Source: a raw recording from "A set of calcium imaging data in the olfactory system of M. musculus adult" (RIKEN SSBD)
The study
In vivo two-photon GCaMP imaging of the adult mouse olfactory system, from sensory neurons to mitral/tufted cells, comparing activity during nasal airflow (natural breathing, artificial sniffing or continuous flow) and during odors at several dilutions.

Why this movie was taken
It is one of many trials and was not chosen for what it shows. The mouse is tracheotomized; mitral/tufted cells (dendrites in glomeruli, inferred) express GCaMP3, brighter when calcium rises. Odor "Hex" (hexanoic acid or hexanal) 1:100, 12 s exposure; onset near 55 s is inferred from other trials, not confirmed here. Artificial sniffing, one cycle per 0.6 s (inferred). Both panels show the same 302 x 24 µm strip, 0.66 µm per pixel. Top: fluorescence, lightly smoothed. Bottom: dF/F against the 48-53 s mean, blurred 4 µm: black no change, red to yellow to white increases, blue to cyan decreases. Frames are 0.093 s apart, each the mean of 3 scans, covering 48.0-75.9 s of an 81 s recording. No motion or bleaching correction, so shifts can mimic signal changes; detector offset is not subtracted.

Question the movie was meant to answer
Does mitral/tufted fluorescence change during odor exposure or with the sniff cycle, and if so where, when and in which direction?

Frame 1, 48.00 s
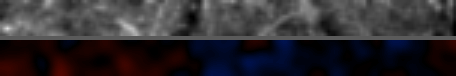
Mitral and tufted cells are the output neurons of the olfactory bulb, and this strip probably crosses their dendritic tufts in two or more glomeruli. In each glomerulus, sensory axons sharing one receptor type release glutamate onto these tufts, while periglomerular and short-axon cells inhibit both sides of the synapse. Excitation lets calcium into the dendrites and GCaMP3 brightens; inhibition can lower resting calcium and dim it. The fine mottled neuropil and a few brighter, thin processes, one curving like a dendrite, fit this arrangement. The dark gaps are probably blood vessels or unlabelled tissue between glomeruli.

Because the mouse is tracheotomized, a pump draws air through the nose, probably every 0.6 s. Airflow alone can drive sensory neurons, mechanically or through ambient odor, so the experiment asks what hexanoic acid or hexanal adds to that rhythm.

The tissue is now at its pre-odor baseline. Calcium signal sits slightly above its reference on the side of the main dark gap with the brightest processes, and slightly below it across much of the other side. Neighbouring glomeruli could be at different sniff phases, but one frame cannot separate that from spontaneous activity, drift or small tissue movement.

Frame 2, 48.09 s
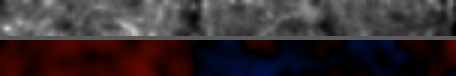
The dendritic tufts on the brighter side of the main gap may be gaining a little calcium together, while those across the gap stay slightly below their reference level. The rise, to about 6% above reference, now fills most of the first territory and stops near the gap, as expected if dendrites there share input from one set of sensory axons and the neighbouring territory does not. Such spread argues against independent pixel noise, but one step of 0.09 s cannot establish an event.

If it is real, the likely cause is a puff of glutamate from sensory axons during one phase of the artificial sniff, reinforced by electrical coupling and glutamate spillover among the tufts, as known from other bulb studies. GCaMP3 could begin to brighten this quickly; its decay of roughly 0.2 s in beating heart cells (PMC4630588) would blunt a 0.6 s rhythm without erasing it. The bright processes hold their place to within about 0.2 µm, so sideways tissue movement is an unlikely cause, though a small focus change remains possible. A return at the sniff interval would favour airflow drive.

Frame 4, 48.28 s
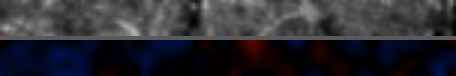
The tufts on the brighter side of the main gap lose the small calcium signal they seemed to be gaining, so that rise was not the start of a sustained response. Their broad signal turns patchy and then slips slightly below reference, falling about 9% within 0.2 s, while the territory across the gap stays near baseline apart from one small patch that strengthens.

The likely reading is the falling phase of a sniff-locked cycle: glutamate release pauses between inhalations, and pumps and exchangers clear dendritic calcium. Dipping below reference would not require inhibition, because the reference averages peaks and troughs together. A small fall at this speed is plausible for GCaMP3, which dims over roughly 0.2 s in beating heart cells (PMC4630588). The bright process keeps its position as it dims, so heartbeat or breathing through the tracheal opening is not visibly sliding the tissue sideways; a slight focus change is not excluded. If airflow drives the signal, the rise should return near 48.7 s.

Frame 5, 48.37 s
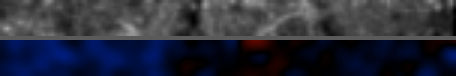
The tufts in the territory that brightened first now dim together, and their calcium signal falls about 7% below reference almost up to the main gap. Patches that were still near baseline at 48.28 s have joined the drop. Dendrites sharing one glomerulus would behave this way if glutamate release from their common sensory axons paused, while pumps and exchangers kept clearing calcium. The low arrives about 0.28 s after the small rise, close to half the inferred 0.6 s sniff, so it could be the trough of an airflow rhythm.

Tissue movement is the weaker explanation: the bright process fades in place along with the neuropil around it, rather than brightening on one flank and dimming on the other as a sliding structure would. A focus change could still dim the territory evenly, and because the tracheotomy separates lung breathing from nasal airflow, breathing movements could have their own rhythm. Across the gap, the small raised patch persists but breaks up, and its surroundings stay near reference, so the whole strip is not dimming equally.

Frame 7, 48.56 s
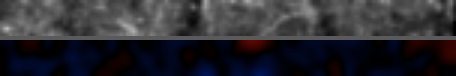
The tufts in the territory that dimmed are recovering together. Their calcium signal stays below reference through 48.46 s, then returns to a near-baseline patchwork within about 0.09 s. If airflow drives this, the next inhalation may be starting to release glutamate from the shared sensory axons, letting calcium back into the dendrites. A rise just before the expected 48.7 s peak fits a 0.6 s rhythm, and GCaMP3 brightens faster than it dims. The signal has not yet clearly exceeded reference, though, so a full cycle is not shown.

The bright process recovers in place with its surroundings, so sideways movement gains no support; only a focus change remains as a movement rival. Across the gap, the small raised patch persists without following this dip and recovery. It could be a locally active dendritic branch whose GCaMP3 signal decays slowly, or a bright structure displaced at the strip's margin. Its independence argues against uniform dimming of the whole strip.

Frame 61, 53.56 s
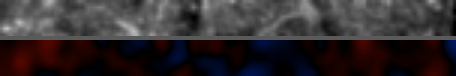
The mitral and tufted tufts are still at their pre-odor baseline, but that baseline is a steady airflow rhythm: the first territory gains and loses calcium with every artificial sniff, about 7% either side of reference, with no lasting change. The cycle repeats every 0.60 s for the whole five seconds, reaching its ninth peak after 48.09 s at 53.47 s. Sensory axons probably release glutamate each time air passes, with no added odor. Other work links such sniff-driven, glomerulus-specific oscillation of projection neurons to mechanosensation (PMC12506969); ambient odor could add to it.

Every part of the territory swings in phase, most where the resting signal is brightest, and the swing ends at the main gap while the tissue shifts sideways by only about 0.1 µm. Calcium explains this better than movement. Each fall spreads over about 0.3 s, which GCaMP3 can follow.

The tufts across the gap carry a much weaker rhythm, about 1%, lagging by roughly 0.2 s. Different glomeruli can follow different sniff phases, as other bulb studies show. The raised patch there had gone by about 49.1 s, so it was transient activity or displacement.

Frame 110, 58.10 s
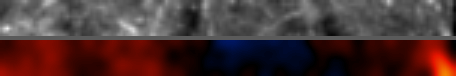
The mitral and tufted dendrites have probably met the odor, and the glomeruli answer in sequence. Tufts at the far margin respond first: from baseline at 54.95 s their calcium jumps almost 30% by 55.23 s, then swings with each sniff between about 20% and 35%. One inhalation carrying odor could do this, since the jump is no faster than the later rises within single sniffs. The same jump in the same place in three repeat trials, without measurable tissue shift, argues against a chance displacement.

The first territory follows, exceeding its pre-odor peaks by 55.88-55.97 s and building over several sniffs. By 57.73 s it peaks near 29% and by 58.01 s falls only to 11%, so both its floor and its swing have grown. Sensory axons probably release more glutamate with each inhalation, while GCaMP3 decay and lingering depolarization bridge the troughs.

Just across the gap, the middle tufts slip about 2% below reference after 56.5 s, as they do by 1-3% in the repeats. Interneurons driven by active glomeruli may be inhibiting them. Farther on, calcium steps up by about 6% near 55.3 s and stays there, so what I treated as one territory is probably at least two.

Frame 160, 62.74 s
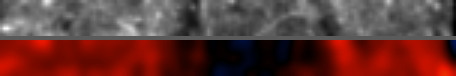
The tufts beyond the second gap have now joined the odor response: weakly raised at 58.10 s, their calcium begins to climb after about 59.5 s and averages some 24% above reference by 62.4-62.7 s, with visibly brighter neuropil. So slow a climb fits growing glutamate release over successive sniffs; other work has recorded slow, facilitating glutamate rises onto mitral/tufted dendrites, including one to hexanoic acid (PMC8059884). Calcium accumulating in the dendrites could add to it.

Both active territories swing on a raised floor, but not together. The far tufts lead by about 0.1 s in nearly every sniff of this interval: here they peak near 62.46 s and the first territory near 62.55 s. Differences in receptor sensitivity, odor arrival or local inhibition could cause this lag. The first territory holds a steady average near 20% and keeps its 0.60 s cycle, which strengthens airflow drive.

The middle tufts remain at or slightly below reference with hardly any swing, so the response is glomerulus-specific; their dip has not deepened, which weakens bleaching and growing inhibition. The far-margin process stays active, rising and falling with each sniff.

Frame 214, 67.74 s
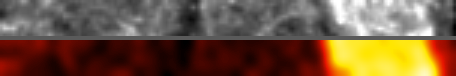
The tufts beyond the second gap have climbed steadily with each sniff and then surged. Their calcium averages about 30% above reference near 63 s and 51% near 66.5 s, with a sniff swing of about 7% either side; from about 67.0 s it leaps within one sniff, to 97% at 67.56 s. The response fills a territory 70 µm wide, close to the median mouse glomerulus of 78 µm (PMC12686850), and stops sharply at the gap, so movement cannot explain it.

The surge begins 12 s after the far-margin jump near 55.0 s, and in three repeat trials it also comes 11.9-12.0 s after that trial's own jump. It is probably a response to the odor ending. Some mitral/tufted cells elsewhere respond to falling concentration (PMC6397952); release from inhibition, recovery from depolarization block or a flow change as the odor is switched off could do it here.

The middle tufts rise at the same moment, from about 2% to 8%, evenly across their territory. Scattered light is unlikely, since they stayed near reference when their neighbour was already at 50%.

The first territory keeps the sniff rhythm on its raised floor, still peaking near 29% at 67.28 s; only its last trough, 7% at 67.65 s, dips below the earlier ones.

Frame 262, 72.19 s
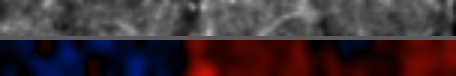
The tufts beyond the second gap have lost their strong calcium response: it halves by 69.0 s and is about 5% above reference by 72.19 s, staying there through a full sniff. Sensory axons have probably stopped releasing extra glutamate, leaving pumps and exchangers time to clear the calcium and GCaMP3 time to dim. Odor removal is the simplest cause, because the first territory loses its response in the same seconds: its sniff peaks shrink from 13% at 67.93 s to 1% by 70.34 s. The far-margin tufts also fade gradually.

The first territory still swings every 0.60 s, lowest near 71.82-71.91 s and recovering by 72.10-72.19 s, but now on a floor about 6-7% below reference and with a smaller swing than before the odor. After-odor inhibition, adapted sensory axons or weakened airflow drive could do this.

The middle tufts do the opposite. Their calcium averages about 12% above reference from 68.4 to 70 s, then about 8%, evenly up to their borders, and swings with the sniff about 0.2 s behind the first territory. Their arched process brightens only in proportion to its surroundings, so a sharper focus does not explain the rise. Release from inhibition is one possible cause. It also argues against uniform bleaching.

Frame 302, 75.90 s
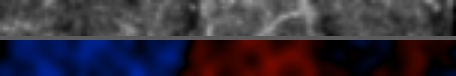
The tufts in the first territory keep following the sniff on a floor below reference, about four seconds after this was first seen. Their calcium is lowest near 75.44-75.53 s, recovers by 75.71-75.81 s and slips again by 75.90 s. That trough comes six 0.6 s cycles after the one near 71.8-71.9 s, so airflow probably still drives glutamate release. Averaged over each sniff the signal stays 6-8% below reference, so the floor has changed little. Lingering inhibition or adapted sensory axons could hold it there; bleaching is less likely, because the neighbouring territories are not lowered.

The tufts beyond the second gap settle to reference and show no renewed strong response, which makes a brief pause less likely and fits odor removal.

The middle tufts are letting go of their after-odor calcium: it averages about 8% above reference at first and about 3% by 75 s, with a sniff swing on top. Their brightening from 75.81 to 75.90 s is the upstroke of one such swing, arriving about 0.2 s after the first territory's peak, as in earlier sniffs. Their arched process brightens in proportion to the neuropil around it, which favours calcium over a tilt through focus.

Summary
Mitral and tufted dendrites gather in glomeruli, where sensory axons sharing a receptor excite them and local interneurons inhibit them; GCaMP3 reports the resulting calcium. Before about 55 s the first territory swung about 7% either side of reference every 0.60 s, following the artificial sniff, while the middle tufts barely moved. At 54.95-55.23 s tufts at the far margin jumped by almost 30%. The first territory followed by 55.9 s and then swung between about 10% and 30%. The middle tufts slipped slightly below reference. The tufts beyond the second gap stepped up weakly, climbed slowly from about 60 s to 51%, then surged to 97% at 67.56 s across 70 µm.

The surge began 12 s after the far-margin jump, and the middle tufts rose with it. Within about 2 s the first territory's response had gone. By 72.2 s the far tufts were near baseline, the first territory swung on a floor 6-7% below reference, and the middle tufts, after averaging 12% above reference, were slowly letting go. The far margin faded gradually.

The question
Answered for this trial, with the stimulus time still inferred. Calcium clearly rose during the presumed odor: at the far margin from 55.0 s, in the first territory from 55.9 s and beyond the second gap most strongly, as 67.74 s against 53.56 s shows. Three repeat trials show the same places and order. Their far-margin jumps fall at different times, 55.0-56.0 s, yet the far surge always follows 11.9-12.0 s later. That fits a 12 s odor beginning near 55 s here. No blank trial was compared, so a flow change at switching is not excluded.

The sniff cycle also changes the signal. The first territory follows it throughout, the far margin and far tufts during the odor, and the middle tufts mainly afterwards, about 0.2 s later than the first territory. The first territory's swing has one sign everywhere, scales with resting brightness, ends at the gap and comes with almost no sideways shift, so calcium is more likely than movement. The tissue drifted sideways by only about 0.7 µm. Decreases were small: about 2% in the middle tufts during the odor, 6-8% in the first territory afterwards. They recur in the repeats, and uniform bleaching would not spare the other glomeruli, but neither inhibition nor its source is shown.

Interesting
1. The strongest glomerulus rose slowly and then surged about when the odor ended, as the middle tufts also rose. The timing is secure across four trials; the cause is not. Some mitral/tufted cells elsewhere respond to falling concentration (PMC6397952), and some juxtaglomerular neurons to odor offset (PMC3578271). Release from inhibition, recovery from depolarization block, or a flow change at switching could each do it. Vary odor duration and dilution, switch clean air as a blank, and image sensory axons and tufts together.

2. During the odor the far tufts peaked about 0.1 s before the first territory in nearly every sniff, and in the repeats. Glomeruli might carry odor information in sniff phase. Confidence in the lead is fairly high, in its size lower, because it is about one frame. Image faster, with pump pressure recorded.

3. After the odor the first territory kept its rhythm on a lowered floor with a smaller swing than before, while the middle tufts stayed raised and swung more. Lingering inhibition or adapted sensory axons in one glomerulus, and release from inhibition in the other, could do this. The opposite changes recur in the repeats, but their mechanism is a guess. Add a calcium-insensitive red marker to exclude focus, then block GABA receptors locally.

